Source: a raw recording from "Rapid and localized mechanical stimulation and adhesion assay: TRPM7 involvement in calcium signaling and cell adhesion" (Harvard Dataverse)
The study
The authors vibrate the soft gel beside human umbilical vein endothelial cells (HUVECs) with a glass probe and image intracellular calcium. One series varies the gel coating; the other, including this file, compares siRNA against TRPM7, an ion channel with a kinase domain, with non-targeting siRNA.

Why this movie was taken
It is one of many recordings made to compare conditions, not chosen as an example. Cells received TRPM7 siRNA two days earlier and sit on fibronectin-coated 20 kPa polyacrylamide at 37 C. Left: DIC. Right: the same field as the YPet/ECFP ratio of the Cameleon calcium sensor (higher = more calcium; log scale, blue <=1.5, cyan 2.0, green 2.7, yellow 3.7, red >=5). Brightness follows sensor fluorescence; colour in dim areas is unreliable. 40x widefield, about 0.4 µm per pixel (inferred). 42 unevenly spaced frames cover 0-1155 s: about 30 s apart at baseline, 5-8 s just after each stimulus, then 30 s. Stimuli are logged in the gaps between frames 10 and 11 (270-422 s) and 26 and 27 (688-799 s). The vibration is not filmed, and the probe's position is not logged. No bleach or drift correction.

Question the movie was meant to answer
Does the calcium ratio in these cells change after each vibration and, if so, where, when and for how long?

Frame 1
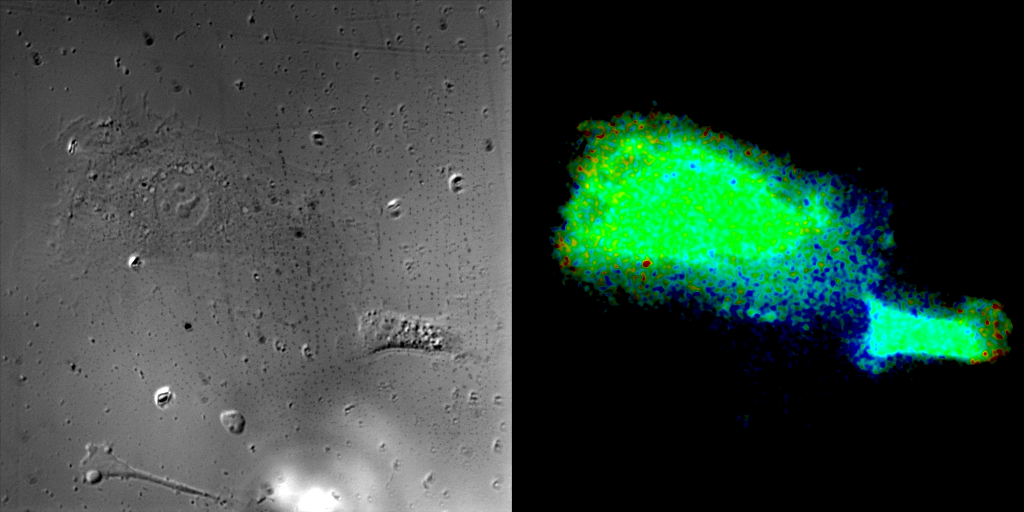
Two sensor-expressing endothelial cells rest on a soft fibronectin gel, apparently at baseline calcium. One is broad and flat, with a nucleus, prominent nucleoli and a granular perinuclear zone thinning into a wide lamella. Its smaller neighbour is narrow, thicker and full of vesicles. A third, spindly cell gives no detectable sensor signal; beside it glows an out-of-focus body, probably the parked glass probe.

Endothelial cells generally hold cytosolic calcium near 100 nM by pumping it out across the plasma membrane and into the ER, so opening a channel or releasing the store raises it quickly. In Cameleon, calcium-bound calmodulin wraps its partner peptide, bringing ECFP and YPet closer and raising the ratio. In other HUVECs, vibrating the gel causes calcium entry that IP3-dependent store release then spreads through the cell (PMC3203865). TRPM7 passes calcium and magnesium, and its kinase can act on myosin II, so losing it could alter entry or tension; the frame cannot show how far the siRNA worked.

Before any stimulus, the ratio is fairly even, about 2.5 through the large cell's body and 2.2 in the small one, with no wave or local hotspot in either. The large cell's dim end facing the small cell reads only about 1.8, and its margins scatter widely; weak fluorescence and stray light from the probe can produce both, so they do not establish calcium microdomains.

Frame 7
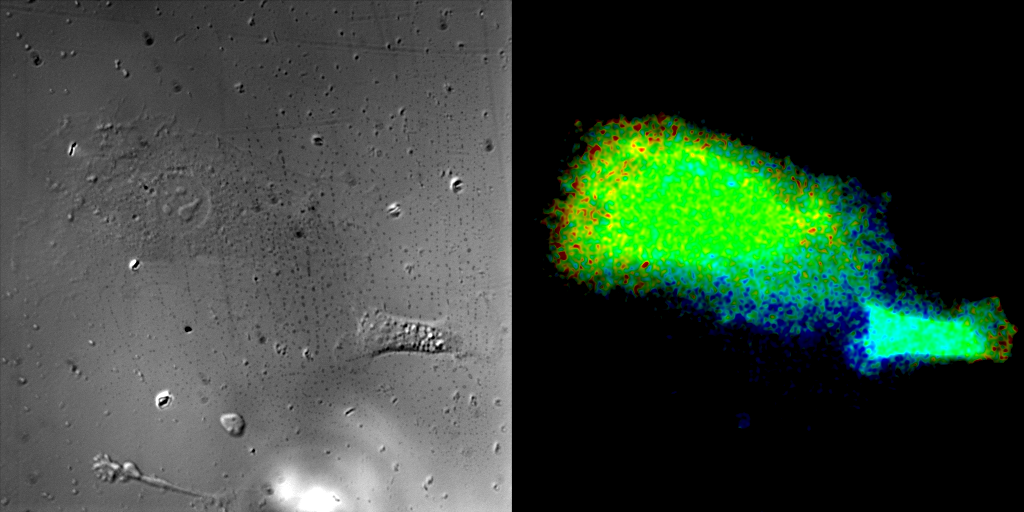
The large cell raises its calcium spontaneously, well before the first vibration. Its ratio first sinks from about 2.5 to 2.3 by 60 s of logged time, so the 0 s value may not have been true rest and could be the tail of an earlier rise. It climbs between 120 and 150 s and reaches about 2.8 across the body by 180 s, this frame, with just over 3 toward the outer end. At 150 s the end facing the small cell leads, already near its peak while the body has risen by less than a tenth; by 180 s the opposite end is also high, but 30 s sampling cannot resolve an origin or a wave.

The small cell stays near 2.2, which argues against a field-wide optical drift and shows the rise is not shared. Spontaneous IP3-receptor release from the ER, perhaps sustained by calcium entry, is a likely source. A later rise after vibration must therefore be judged against this activity.

The spindly cell's fan-shaped end, which carried a few blebs at the start, rounds up and becomes a cluster of blebs, probably where actomyosin pressure lifts membrane off the cortex; whether it is retracting or dying is unclear.

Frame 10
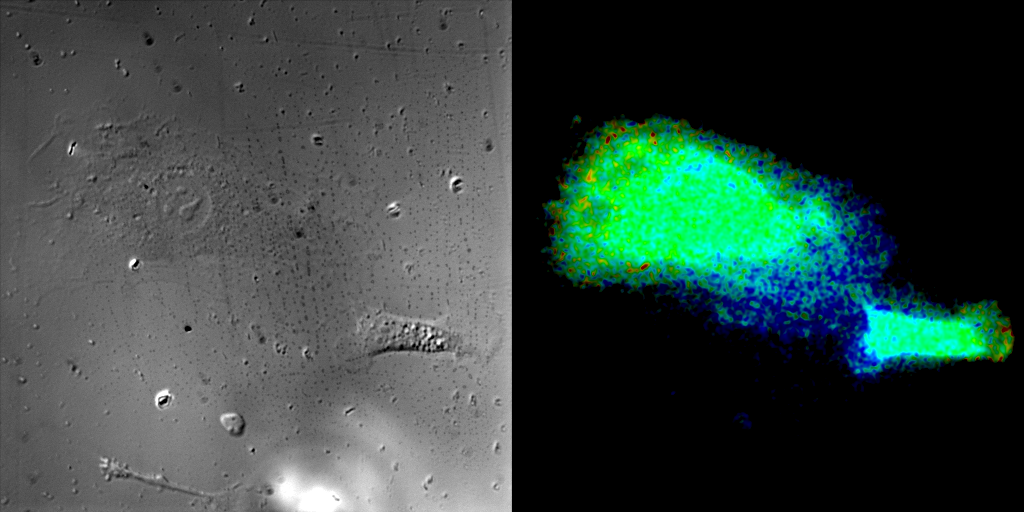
The large cell clears its spontaneous calcium rise quickly. Its ratio falls from about 2.8 to about 2.4 across the whole body within one 30 s interval, by 210 s of logged time, then holds there through 270 s, close to the level before the rise. The elevation lasted about 90 s in all and nearer 45-50 s at half height, a discrete transient, which weakens the idea of sustained calcium entry. Probably IP3 receptors closed while SERCA refilled the ER and plasma-membrane pumps exported the rest; the ratio cannot separate these routes. The fall is too coarsely sampled to show where recovery began. The small cell again stays near 2.2.

At the large cell's outer lamella, away from the small cell, a curved membrane ridge stands out along the edge from 210 s and persists, probably an actin-driven ruffle, though a slight focus change could sharpen it. It follows the transient, but one event cannot show that calcium caused it.

The spindly cell's blebs shrink, leaving a smaller, ragged end that has drawn in several micrometres. Such reversal suggests cortical actin rebuilding beneath them, and makes terminal blebbing less likely.

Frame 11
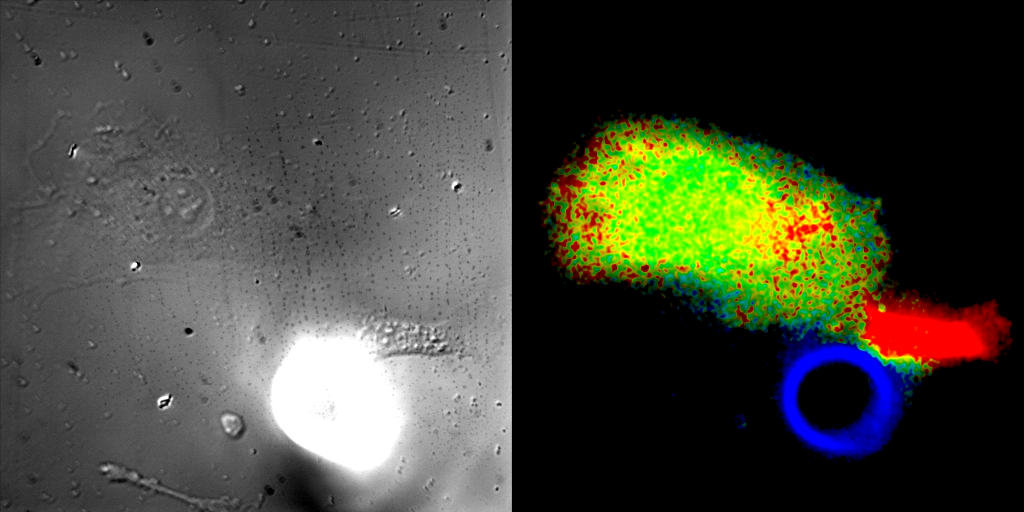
The small cell responds strongly to the first vibration: its calcium ratio goes from about 2.2 to at least 5 along almost its whole length, and the display saturates. About 152 s and the stimulus lie unseen since the last frame (logged 270 and 422 s), so where the rise began cannot be seen.

The large bright body that sat near the spindly cell through the baseline, probably the glass probe, now lies against the small cell's inner end. Its own ratio is low, so stray light from it should dilute the cell's signal rather than raise it. Gel strain probably opened stretch-sensitive or other entry channels, amplified by IP3-receptor release; in other HUVECs, removing external calcium abolishes most responses to such vibration (PMC3203865). Membrane injury could also do this, though the retained sensor argues against gross lysis.

The large cell rises too. Its body reaches about 3.2, above the 2.8 of its spontaneous peak, and the end facing the small cell climbs to about 3.3-3.9 despite the probe's diluting light. A rise this large, present throughout the cell in the first frame after vibration, is probably evoked. Still higher values at the dim outer end may be partly stray light or noise. TRPM7's role needs controls.

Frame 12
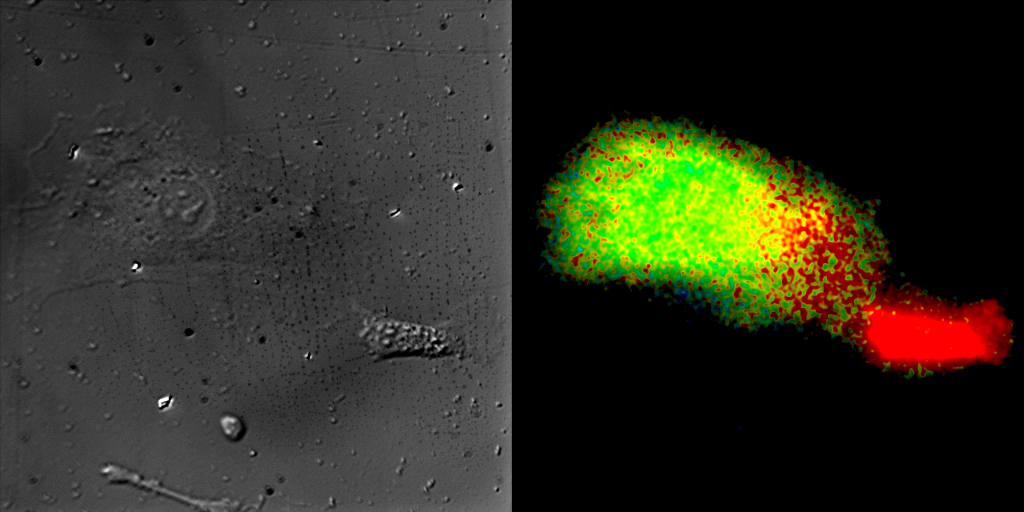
The large cell now shows a cell-wide calcium rise with a lopsided peak, highest at the end facing the small cell and the probe's last position, where much of the ratio reaches 5 or more. Its body stays near 3.2, so the rise is not confined to that end, and the high values at its outer margin have fallen from nearly 4 to about 3.2; those were probably partly noise or stray light. The asymmetry suggests entry or store release concentrated where the gel was strained most, or a signal from the small cell by ATP or gap junctions, while the raised body suggests store release spreading it. But the facing end is dim, and the departed probe's low-ratio light may have masked a peak already present.

The small cell remains saturated along its whole length. This frame, logged at 429 s, follows the last by only 7 s, so this says little about duration. The bright body's withdrawal supports its being the probe. With the glare gone, the small cell's outline and vesicles look intact and its sensor is retained, further evidence against gross rupture, though a small, resealable membrane wound remains possible.

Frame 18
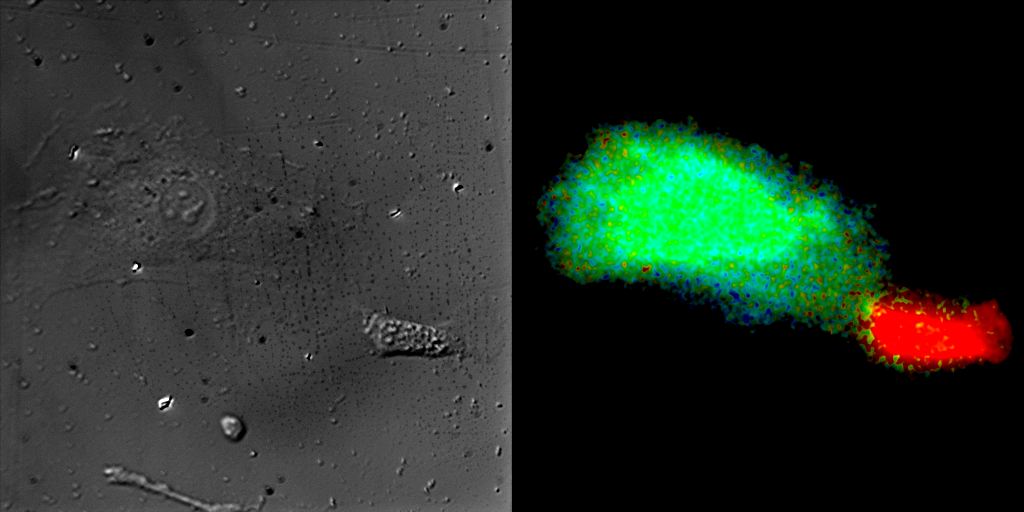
The large cell clears its post-vibration calcium rise. The end facing the small cell loses most of its excess within two frames, with a time constant of about 8 s, and the body declines from about 3.2 to about 2.4, its pre-stimulus level, over about 10-12 s. All is settled by 464 s of logged time, some 35 s after the peak. No wave travels outward as it falls, so pumps and diffusion probably remove the calcium once entry or release stops. The facing end settles near 2.6 rather than its earlier 1.8, but dim margin near the parked probe also reads higher while the far margin does not, so the probe's departure explains this better than lasting calcium.

The small cell remains saturated, though about a tenth of its interior now dips just below 5; any larger recovery is hidden. Persistent influx, a leaky membrane wound or overwhelmed pumps could sustain this. Its bright body shortens by roughly 1.5 µm with focus steady, possibly from calcium-driven myosin contraction.

At the large cell's outer lamella, the curved ridge persists and straightens while a fold beside it thickens, probably actin remodelling or edge retraction.

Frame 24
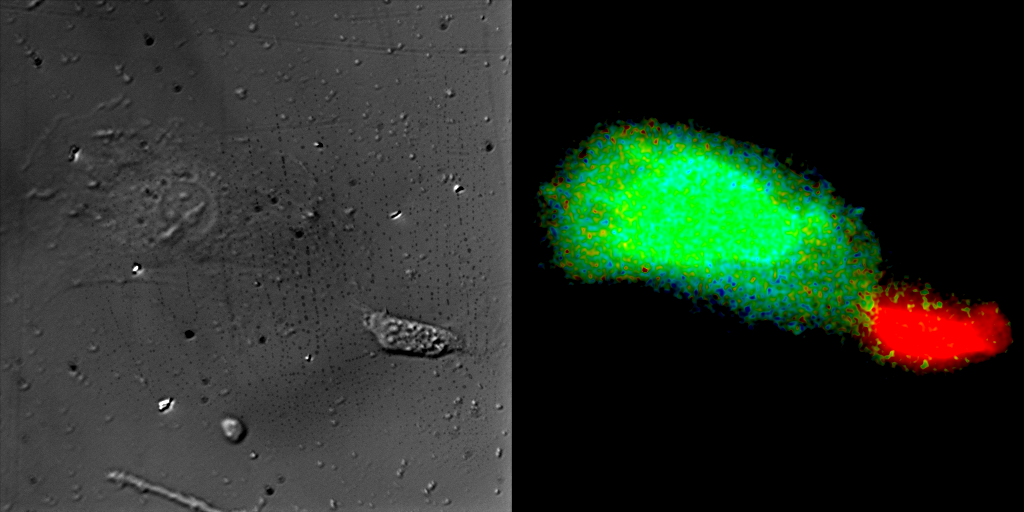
The large cell makes another calcium transient with no new vibration logged. Its ratio starts near 2.4, climbs slowly from the first 30 s frame (508 s of logged time), peaks near 2.75 across the body at 568 s, with about 2.9 toward the outer end, and is back near 2.5 by 628 s. It lasts about two minutes, or some 85 s at half height, so it is smaller and slower than the pre-stimulus event, which reached 2.8 and fell within 30 s. Slow, irregular IP3-receptor release with SERCA and membrane-pump recovery could fit both. Neither transient matches the 3.2 the body reached after vibration, which also decayed with a time constant near 10 s, so that rise exceeds the spontaneous activity seen here; nor does the signal of 5 or more at the end facing the small cell recur. A loose particle drifts over the cell, but the rise begins before it arrives.

The small cell stays saturated some three minutes after vibration, favouring continuing influx or failed extrusion over one store release. It retains sensor, and its bright body has shortened by about 3 µm since vibration with a smoother edge, fitting slow contraction, although focus may have shifted slightly.

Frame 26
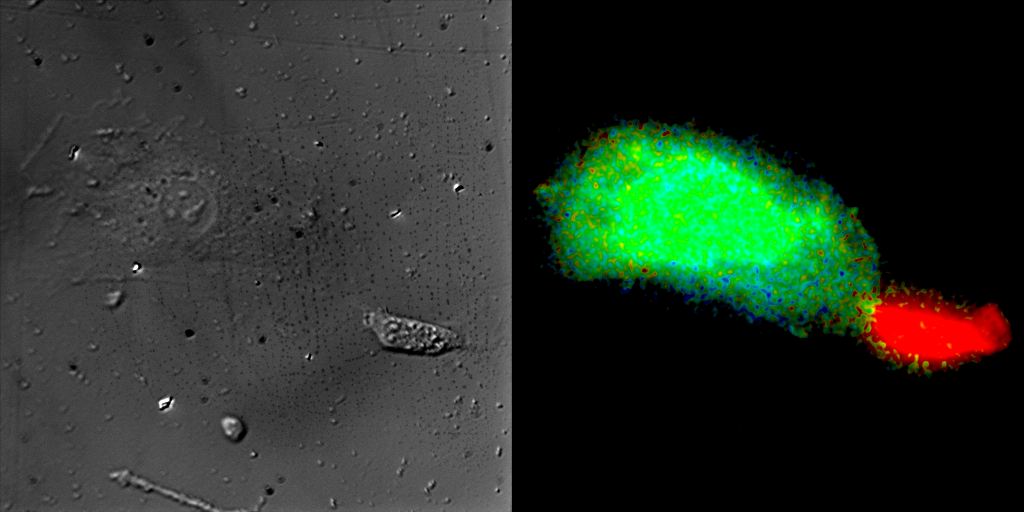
The large cell holds its resting calcium balance, with release and entry matched by pumping. Its body stays near 2.5 and no new transient begins, including at the end facing the small cell, which reads about 2.6. This is frame 26, logged at 688 s, so it is the last baseline before the second vibration. The large cell therefore starts from rest, though its spontaneous transients mean a modest body-wide rise would still be ambiguous.

The small cell remains saturated about four and a half minutes after its first high frame. A few interior flecks dip below 5, too sparse and changeable to show recovery. Sustained entry, through channels or a leak, still fits best, and its retained sensor and largely kept outline argue against gross rupture. With its ratio at the display ceiling, it cannot reveal a further rise after the next stimulus.

A rounded body beside the large cell's lower lamella carries no separate sensor signal. It is the particle that passed over the nucleus in the preceding frames, so it is drifting debris rather than a bleb.

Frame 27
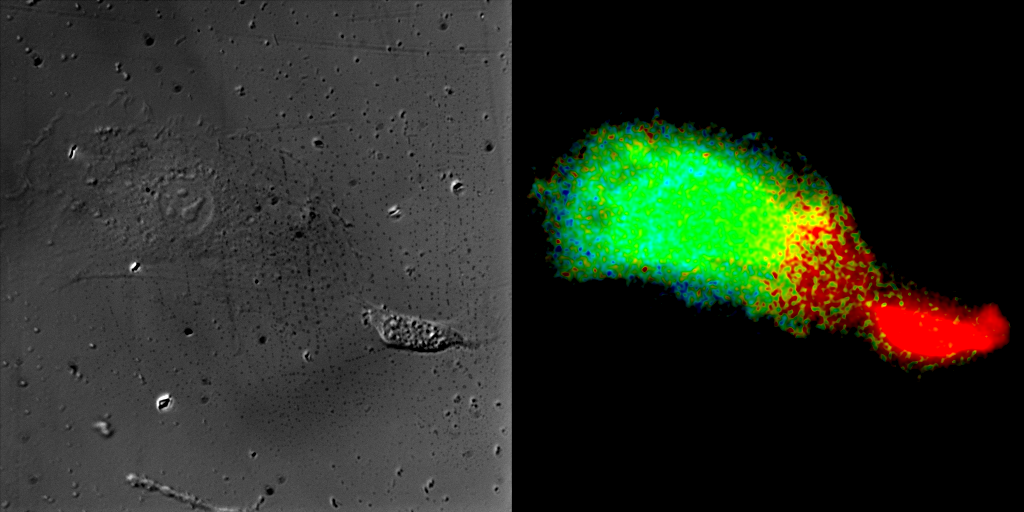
The large cell answers the second vibration with a local calcium rise at the same end as before, the one facing the small cell. This is frame 27, logged at 799 s, so about 111 s and the stimulus lie unseen since the last frame. That end goes from about 2.6 to a median near 4.7, with two-fifths of it at 5 or more, grading through about 3.5 to roughly 2.7 over the nucleus, with the far end near rest. The steep gradient suggests entry or store release confined to the strained region, with pumps and buffers limiting spread. The body, which reached 3.2 after the first vibration, barely rises here. In other HUVECs, blocking store release turns cell-wide responses into local ones (PMC3203865), so the store probably amplified less this time, although weaker strain or a later first frame could do the same.

The recurrence strengthens the case that vibration evokes this signal, and no probe glare is visible now. The same end rested before this stimulus while the small cell was saturated, so passive calcium leakage through gap junctions is an unlikely cause; vibration-released ATP remains possible.

The small cell stays at the ceiling, hiding any response. The spindly cell's free end has drawn in about 7 µm across the gap. The large cell's thin, scalloped outer lamella is clearer, possibly from refocusing rather than spreading.

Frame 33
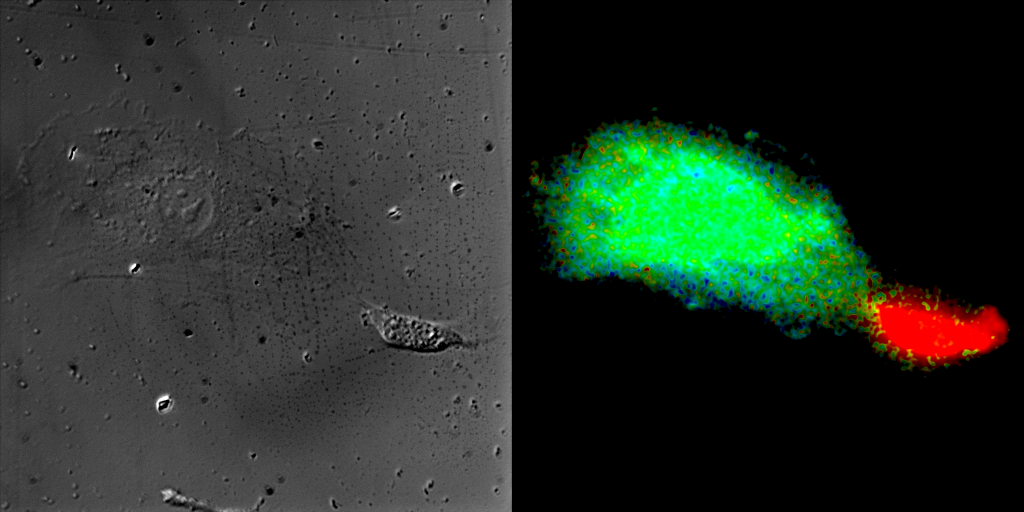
The large cell clears its second local calcium rise more slowly than its first, with a time constant near 14 s against about 8 s. The end facing the small cell falls from 5 or more steeply over the four short-interval frames to 825 s of logged time, then reaches its resting 2.5-2.6 by 855 s. Meanwhile the body edges up from about 2.6 to 2.7 at 805-811 s before settling near 2.5, and the far end peaks last, about 12 s after the first frame. This small, delayed rise fits calcium spreading inward while pumps remove it; buffered diffusion probably covers only a few tens of micrometres in that time, so a weak IP3-receptor contribution at the far end is likely, but no strong regenerative wave crosses the cell. The similar place and recovery after both stimuli support a brief, evoked source there.

The small cell stays saturated, so its response to this vibration remains unreadable. Beside it, the large cell's free margin begins to draw inward by about 3 µm, perhaps through myosin tension at the recently stimulated end.

The spindly cell's free end pulls back about 10 µm within the 30 s between 825 and 855 s, after hardly moving in the short-interval frames. Such a sudden step suggests an adhesion giving way and the tensed process recoiling, rather than gradual crawling. Vibration may have weakened that adhesion, but the delay leaves the link uncertain.

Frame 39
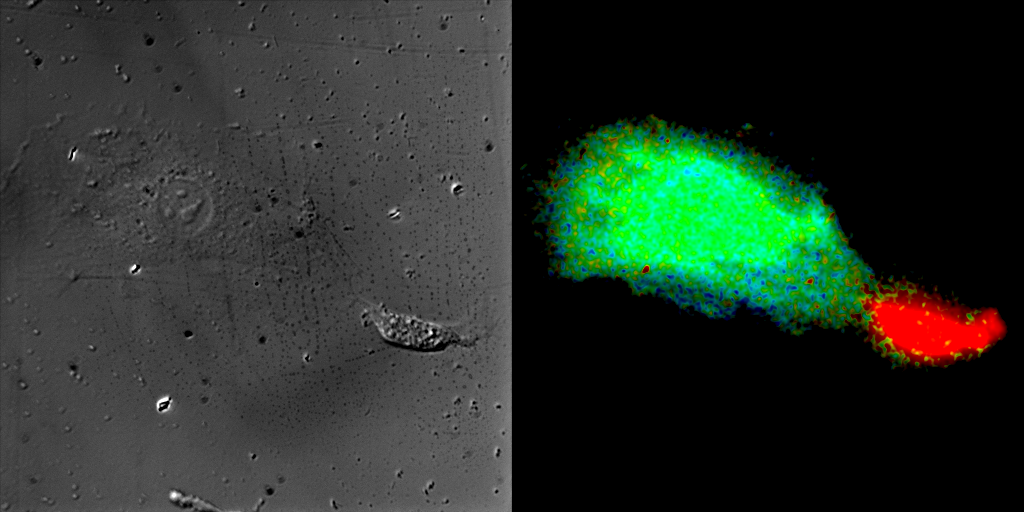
The large cell keeps its calcium at rest for roughly three minutes after its second response. Its body stays near 2.5, with only brief flecks above 3 at the end facing the small cell, no more than noise. No spontaneous transient appears, so either these events are irregular or they have become less frequent. The local response leaves no lasting elevation, which fits a source that shut off.

The large cell changes shape at that same end. Its free margin beside the small cell draws in by about another 3 µm and becomes an inward-curving edge, with fine taut lines along it, as expected where tensed actin bundles span between adhesions. The retraction comes after the calcium signal has gone, so a lasting effect on myosin or adhesion is possible but not shown.

The small cell is still saturated more than ten minutes after it was first seen high, while keeping its sensor and elongated shape. Its pumps have not restored a readable level, probably because entry continues.

The large cell's outer lamella seems to lie a few micrometres farther out, suggesting slow spreading, though refocusing could contribute. The spindly cell's end retracts slightly further.

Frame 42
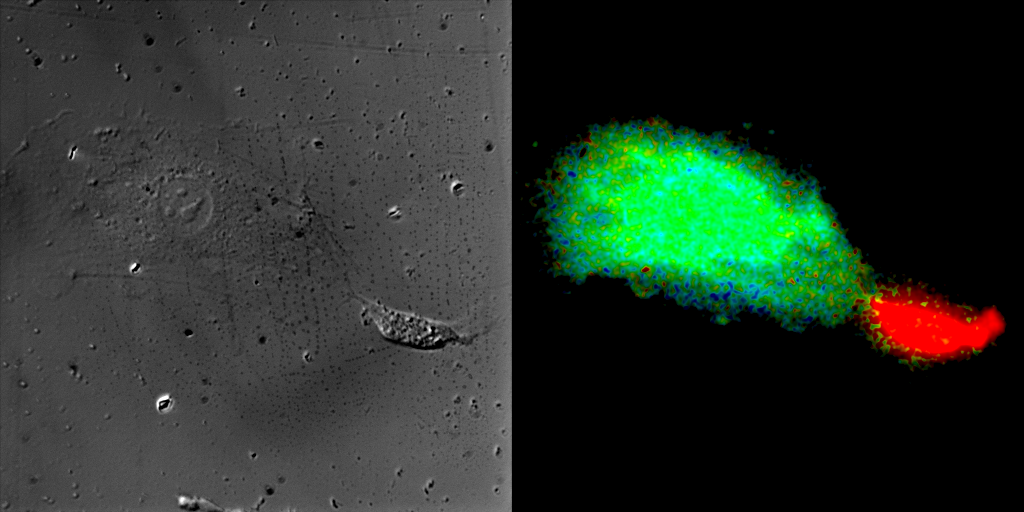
The large cell keeps release and entry matched by pumping to the end of the recording. Its body stays near 2.5, and the end facing the small cell shows only shifting noise. With no transient since the second response, its earlier spontaneous release looks irregular rather than rhythmic; whether vibration dampened it cannot be judged.

The small cell remains saturated about twelve minutes after its first high frame, with only scattered flecks below 5. Continuing entry or failed extrusion remains likely, while its retained sensor and elongated outline argue against gross lysis.

The spindly cell's end draws back another 4 µm or so, gradually, consistent with continued contraction after its earlier recoil.

Overall, the large cell shows two brief rises after vibration, the first cell-wide with a peak at the end facing the small cell and the second largely confined to that end; the small cell shows one lasting rise, its second response hidden by saturation. These support a mechanically evoked signal persisting after TRPM7 siRNA, but without knockdown levels and matched controls these two cells cannot define TRPM7's contribution.

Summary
The endothelial cells keep cytosolic calcium low by matching entry and store release with pumping. Times here are logged times. The large cell holds a ratio near 2.4-2.5 but makes two spontaneous, body-wide transients, probably through IP3-receptor release: one to about 2.8 at 180 s, lasting some 50 s at half height, and a slower one to about 2.75 at 568 s, lasting some 85 s. By the first frame after vibration (422 s), the small cell has gone from about 2.2 to at least 5, where it remains through 1155 s. The large cell's body rises to about 3.2, above either spontaneous peak, and by 429 s much of its end facing the small cell reads 5 or more; all this clears with a time constant of about 8-12 s. The second vibration evokes a rise at the same end (799 s) that hardly reaches the body and clears more slowly, with a time constant near 14 s. The strained gel probably opens entry channels locally, with store release spreading the first response, and pumping and diffusion remove the calcium. The spindly cell blebs, then recoils and retracts.

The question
Partly. The large cell's calcium ratio rises after each vibration: throughout the cell after the first, peaking at the end facing the small cell, and mainly at that end after the second. It recovers by about 464 s and by about 855 s. The small cell's whole length rises after the first vibration and stays high for about twelve minutes; saturation hides its true amplitude, any partial recovery and any second response. Onset and spread fall in the unfilmed gaps. In three other TRPM7-siRNA recordings of this dataset the cell-wide ratio changes by no more than about 4% after vibration, and by less than a tenth even near its strongest point, whereas two non-targeting cells rise by about 60-70% at one end. These two cells therefore respond unusually strongly for their condition, perhaps from weak knockdown, a closer probe or injury. A handful of cells without knockdown levels cannot show what TRPM7 contributes.

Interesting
The small cell's lasting rise contrasts with its neighbour's recovery. Continued entry, perhaps through a small membrane wound from the nearby probe, could explain it. The difference is clear, the cause uncertain. Adding a membrane-impermeant dye during vibration, then removing external calcium, would separate a wound from channel entry; a lower-affinity sensor would reveal hidden changes.

The large cell responds throughout after the first vibration but almost only locally after the second. In other HUVECs, blocking PLC or emptying the ER store makes responses mainly local (PMC3203865), so the store may have been less ready the second time. Weaker strain is an equal possibility, and confidence is low. An ER calcium sensor, with the probe position recorded, would distinguish them.

The large cell's free margin beside the small cell draws in by about 6 µm between 811 and 1065 s, with fine taut lines along it, while its outer lamella appears to extend. Local calcium may drive myosin contraction and repolarise the cell. Confidence in the retraction is moderate to high; the link to calcium is a guess. Membrane and myosin markers, with blebbistatin or BAPTA, would test this.

